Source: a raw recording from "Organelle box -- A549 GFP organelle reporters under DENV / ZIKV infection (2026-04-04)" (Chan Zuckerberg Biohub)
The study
Live A549 human lung adenocarcinoma cells, each well carrying one GFP-tagged organelle marker, were imaged in 3D every 6 h on a spinning-disk confocal, either uninfected or infected with Dengue or Zika virus. The GOLGA2 line has two replicate sets of the three conditions, with 18 fields per condition.

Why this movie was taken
It is one uninfected control field (well B4), a reference for the infected wells; it was not chosen for what it shows. Left panel: GFP-tagged GOLGA2, a Golgi marker, in grey, as the archive's maximum projection, which may not span the cells' whole depth. It is reduced in size and shown with gamma 0.7 and fixed contrast; the brightest parts can saturate. Right panel: label-free phase of the same field, one plane, reconstructed from brightfield. Nucleus and membrane predictions are not shown. Scale 0.352 µm per pixel. Five frames, at 0, 6, 12, 18 and 24 h after the first; filming began a few hours after virus was added to the infected wells. Cells can move, divide or detach unseen between frames. Bleaching, drift and focus are uncorrected, and fields of one well may overlap.

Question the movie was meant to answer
Without virus, what do the Golgi marker's shape, position and brightness, and the cells' number and form, do over 24 h, if anything?

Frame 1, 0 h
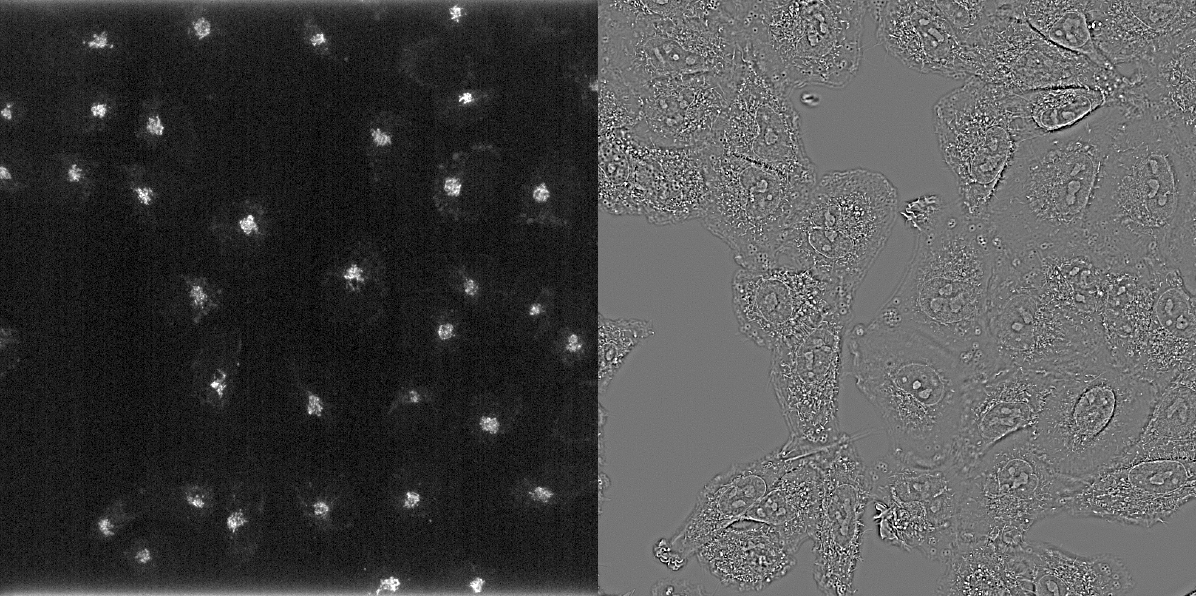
These are A549 lung epithelial cells, each with a Golgi apparatus reported by GFP-tagged GOLGA2 (GM130), a matrix protein of the cis face, where cargo arrives from the ER. In other mammalian cells, GM130 helps capture incoming vesicles and link stacks into a ribbon, which dynein gathers along microtubules near the centrosome. The ribbon normally breaks up in mitosis and reforms in the daughters. Dengue and Zika viruses use the ER and secretory pathway, so this uninfected field shows how much the Golgi changes through ordinary growth, division and migration.

At the start, the cells are in interphase as far as can be seen: they lie flat, with intact nuclei and clear nucleoli, and none is obviously rounded for division. They form a partial sheet with open spaces left to spread into. Most have a single compact Golgi about 5–8 µm across, beside or overlapping the nucleus in projection, as expected if microtubules are holding the ribbon together. The close-up resolves each into a knot of short, bright elements; a few are looser, with strands reaching outward, probably reflecting cell shape or ribbon orientation. Faint surrounding signal may be GOLGA2 off the ribbon, or autofluorescence. Marker brightness varies modestly between cells, so later changes must be judged against this spread.

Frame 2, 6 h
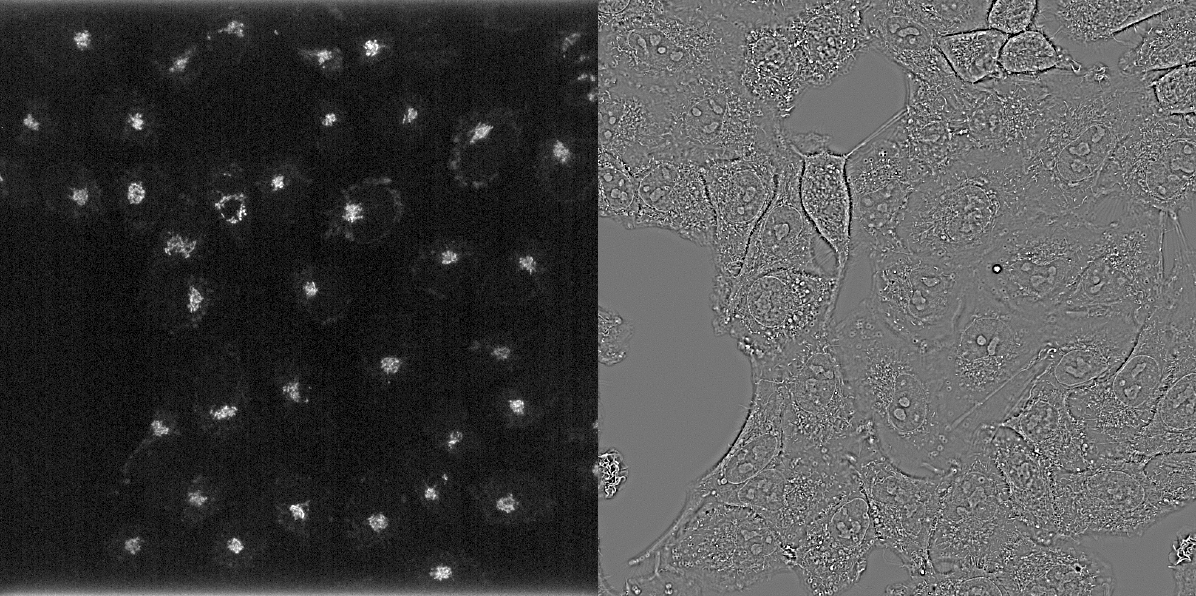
The uninfected cells keep their Golgi ribbons largely assembled while the sheet rearranges and probably grows. The upper gap has narrowed as cells spread or shift into it, and there are slightly more Golgi bodies in view, about forty against thirty-five, though movement across the field edges could explain that. Near the top, a cluster of small, sharply bordered cells may be recent daughters, but no division was caught. Two of them lack a clear Golgi, perhaps through weak marker expression or because it lies outside the projected depth.

The main exception is a narrow, tapered cell beside the gap, whose GOLGA2 forms an open ring of bright pieces roughly 8–9 µm across. The hole is only about 5 µm wide, much smaller than the nuclei of flat neighbours, so the ring probably does not encircle the nucleus. It may be a curled ribbon in a contracted cell, or be loosening before or reassembling after mitosis; one frame cannot separate these. A neighbour's Golgi is also spread out, although that cell is flat. Elsewhere, faint signal outlines a few nuclei more clearly than before, suggesting a perinuclear pool of marker or autofluorescence. Ribbon loosening therefore occurs here without virus.

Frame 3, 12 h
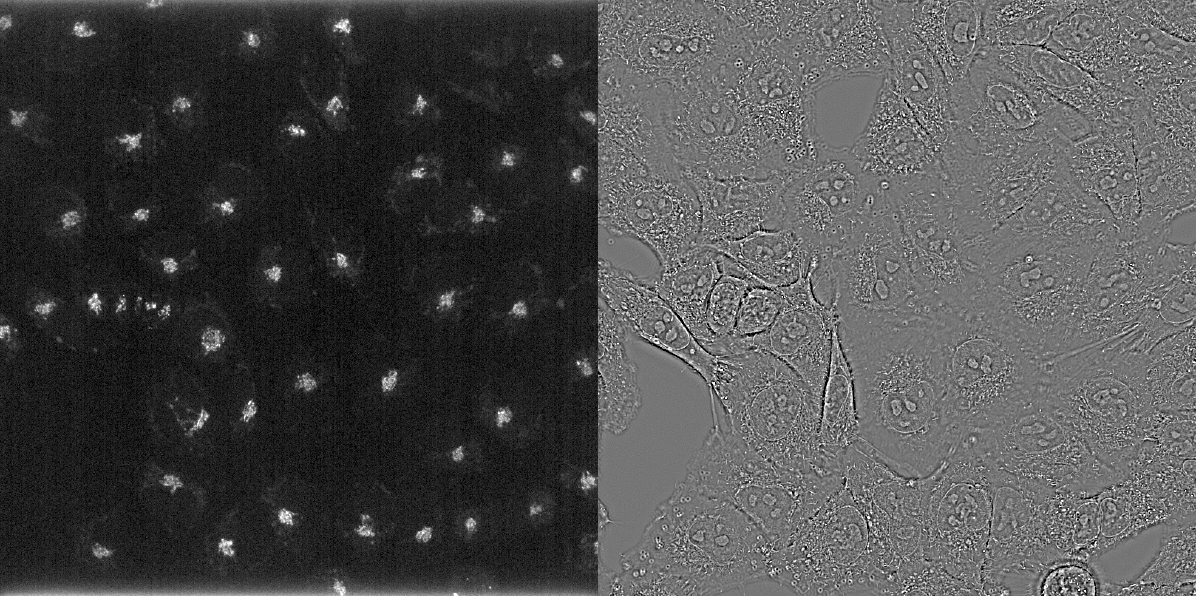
The sheet keeps growing into its free space, and one division has probably just finished. Beside the left-hand gap, two small, sharply bordered cells lie side by side, looking like daughters that have not yet flattened. Each holds two separate GOLGA2 clusters, one nearer the shared border and one farther away, though the inner one on the left is faint. During cytokinesis the reforming Golgi gathers on two sides of each daughter nucleus, and the part near the intercellular bridge later joins the rest [PMC6713163], so these are probably such twin Golgi. The division itself fell between frames, and a link to the 6 h ring cell cannot be traced.

At the lower edge, a newly rounded cell has no compact Golgi, only a few small specks. This fits mitotic dispersal, and rounded cells in other fields of this experiment show similar scattered specks, but detachment is not excluded.

Not every loose ribbon accompanies division. Below the daughters, a large flat cell has strands spread from its Golgi over an intact nucleus about 18 µm wide. It could be unlinking its ribbon in G2, as cells do before mitosis [PMC10941482], or simply be well spread.

The small cluster near the top has given way to flat cells, two of which still show no ribbon. Both gaps have shrunk, and most Golgi stay compact. Fragmentation here is local, and in the daughters probably cell-cycle driven.

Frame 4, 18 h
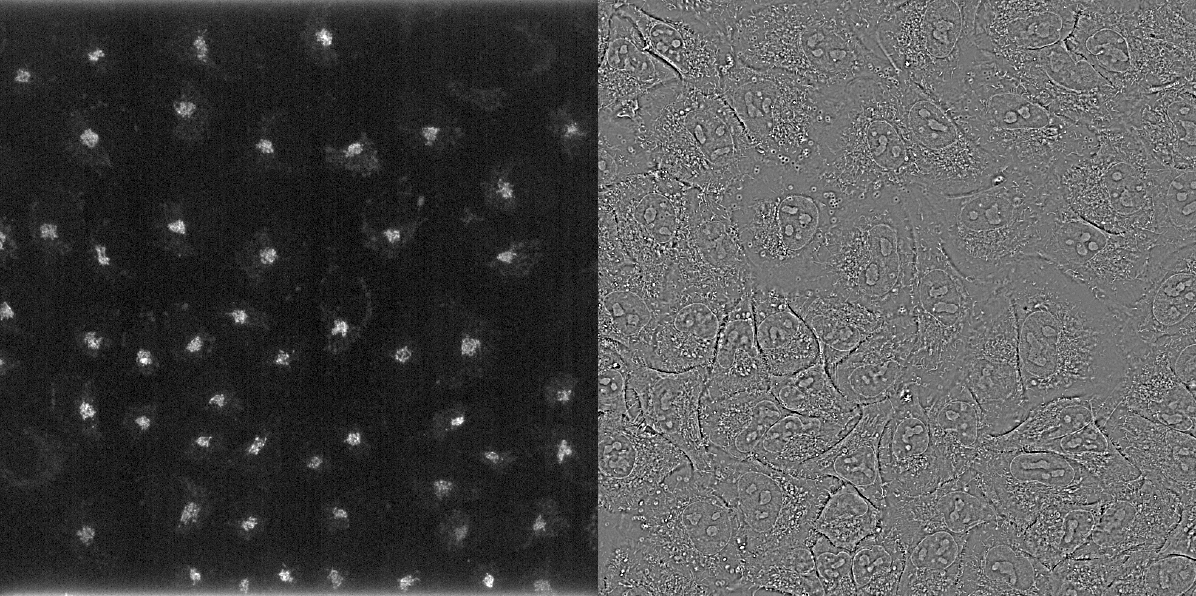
The uninfected cells have closed their sheet, and almost every Golgi is now one compact ribbon. The left-hand gap is gone and smaller cells pack the lower half of the field. The smooth areas farther up are probably thin, spread cell margins, since they carry fine texture that the earlier bare gaps lacked. There are slightly more Golgi bodies, just over fifty against the mid-forties, which fits division plus crowding. Two ribbonless cells and their border junction in the upper right stay within about 10 µm of their earlier place, so the field has not moved far; elsewhere the cells have rearranged so much that most cannot be matched to 12 h.

The row of Golgi clusters in the presumed daughters is no longer visible; small cells in that region each hold a single knot. This fits reassembly of the ribbon within 6 h, probably by dynein-driven gathering and stack fusion, though those daughters cannot be traced. No rounded cell remains in view, and the one at the lower edge could have divided, detached or moved out.

Several cells show faint haze beside the Golgi or around the nucleus without clear ribbon loss, so it is not by itself evidence of dispersal.

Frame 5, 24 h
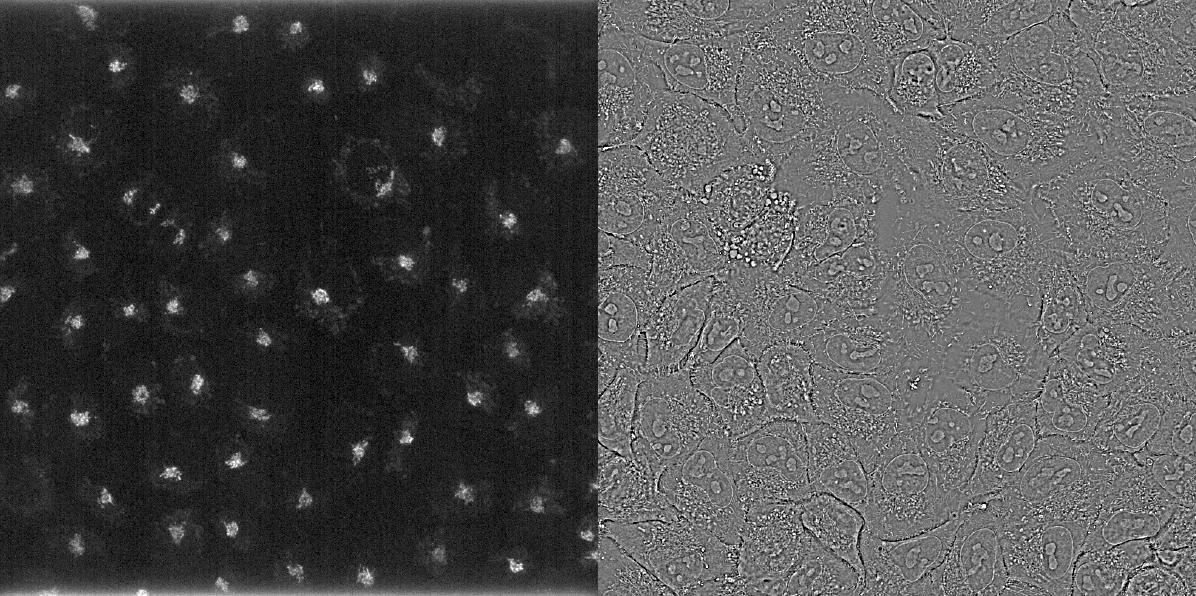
The uninfected sheet keeps crowding while most Golgi ribbons stay compact. Golgi bodies number in the high fifties, against just over fifty at 18 h; division or movement across the field edges could explain the increase. Each Golgi has little changed since 18 h, but the typical one now carries about two-thirds of its 0 h marker signal, being both dimmer and probably slightly smaller. Younger, smaller cells would give this; bleaching or focus could account for the dimming.

One new exception lies left of centre, where a dark-edged, granular, bubbly pair, parted by an internal border, has replaced flat cells. GOLGA2 forms a broken row across it: a bright piece at each outer end and a smaller one on each side of the border. This mirrored arrangement resembles the twin Golgi at 12 h, so recent division is the likelier reading. The bubbly surface still leaves cell death possible, because Golgi also fragment in apoptosis. A large cell in the upper half has a ribbon drawn into an open arc over its nucleus, although its neighbours are compact.

A few central cells can probably be matched to 18 h by their distinctive haze, and their ribbons are still compact, which supports haze not being a step toward dispersal. No bare substrate is evident, so the sheet remains closed. Without virus, fragmentation here is occasional and local, with no field-wide dispersal.

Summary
GOLGA2 marks the cis-Golgi, which in most mammalian cells is linked into a ribbon, gathered near the centrosome by dynein and taken apart during mitosis. At 0 h these A549 cells form a partial sheet, and most have one compact Golgi beside or over the nucleus. At 6 h cells move into the free space, and one tapered cell has an open ring of Golgi pieces. By 12 h the gaps have shrunk; two small adjacent cells, probably new daughters, each hold two Golgi clusters, a rounded cell has only specks, and a large flat cell has a loosened ribbon. At 18 h the sheet is closed, the row of clusters is no longer visible and small cells there have single knots, consistent with ribbon reassembly. At 24 h the sheet is more crowded and mostly compact, with one mirrored broken row in a bubbly pair and one open arc. Golgi bodies in view rise from about 35 to the high fifties, which fits proliferation plus movement into the field.

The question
Largely answered for this field. Without virus, most Golgi stay compact and near the nucleus in all five frames. Golgi number rises by well over half, and the cells close their sheet and pack together, so the covered area per Golgi falls by about a quarter. The typical Golgi does change: its total marker signal falls by about a third over 24 h, with lower peak brightness and probably a smaller area. Signal per Golgi also falls in three other uninfected fields, by about 20–40%, though not significantly in one. A dimmer or smaller Golgi, like isolated fragmentation, therefore cannot by itself be credited to infection. Open or fragmented Golgi are local exceptions at 6, 12 and 24 h, some in flat cells with intact nuclei. The movie does not settle their causes: no division or death was followed through, and most cells cannot be traced across 6 h. Division and migration cannot be separated in the count, bleaching and focus are uncorrected, and one field cannot give a rate.

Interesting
1. Two rows of GOLGA2 clusters, at 12 and 24 h, each lie across a pair of cells with two pieces on either side of the border. This matches the twin Golgi described during cytokinesis [PMC6713163]. I am fairly confident of the first and moderately of the second, whose bubbly surface could mean cell death. Imaging every 5–10 minutes with a DNA marker and a caspase reporter would separate them.

2. Two neighbouring cells in the upper right show intact nuclei but no bright ribbon at 12, 18 and 24 h, only faint haze. Two small sharply bordered cells nearby also lacked a ribbon at 6 h. These may be the same weakly expressing cells or their kin, in which case some haze could be autofluorescence; a ribbon outside the projection is less likely over so many frames. Confidence is moderate. Parental A549 cells and GM130 antibody staining would test it.

3. Signal per Golgi falls as the cells crowd. Golgi grow with the cell through the cycle and nearly double by the end of G2 [PMC6471639], so smaller or younger cells could carry less Golgi; bleaching could also lower the signal. Confidence is low to moderate. Segmenting full 3D stacks and comparing Golgi with cell volume, at several plating densities and with a bleaching control, would test it.

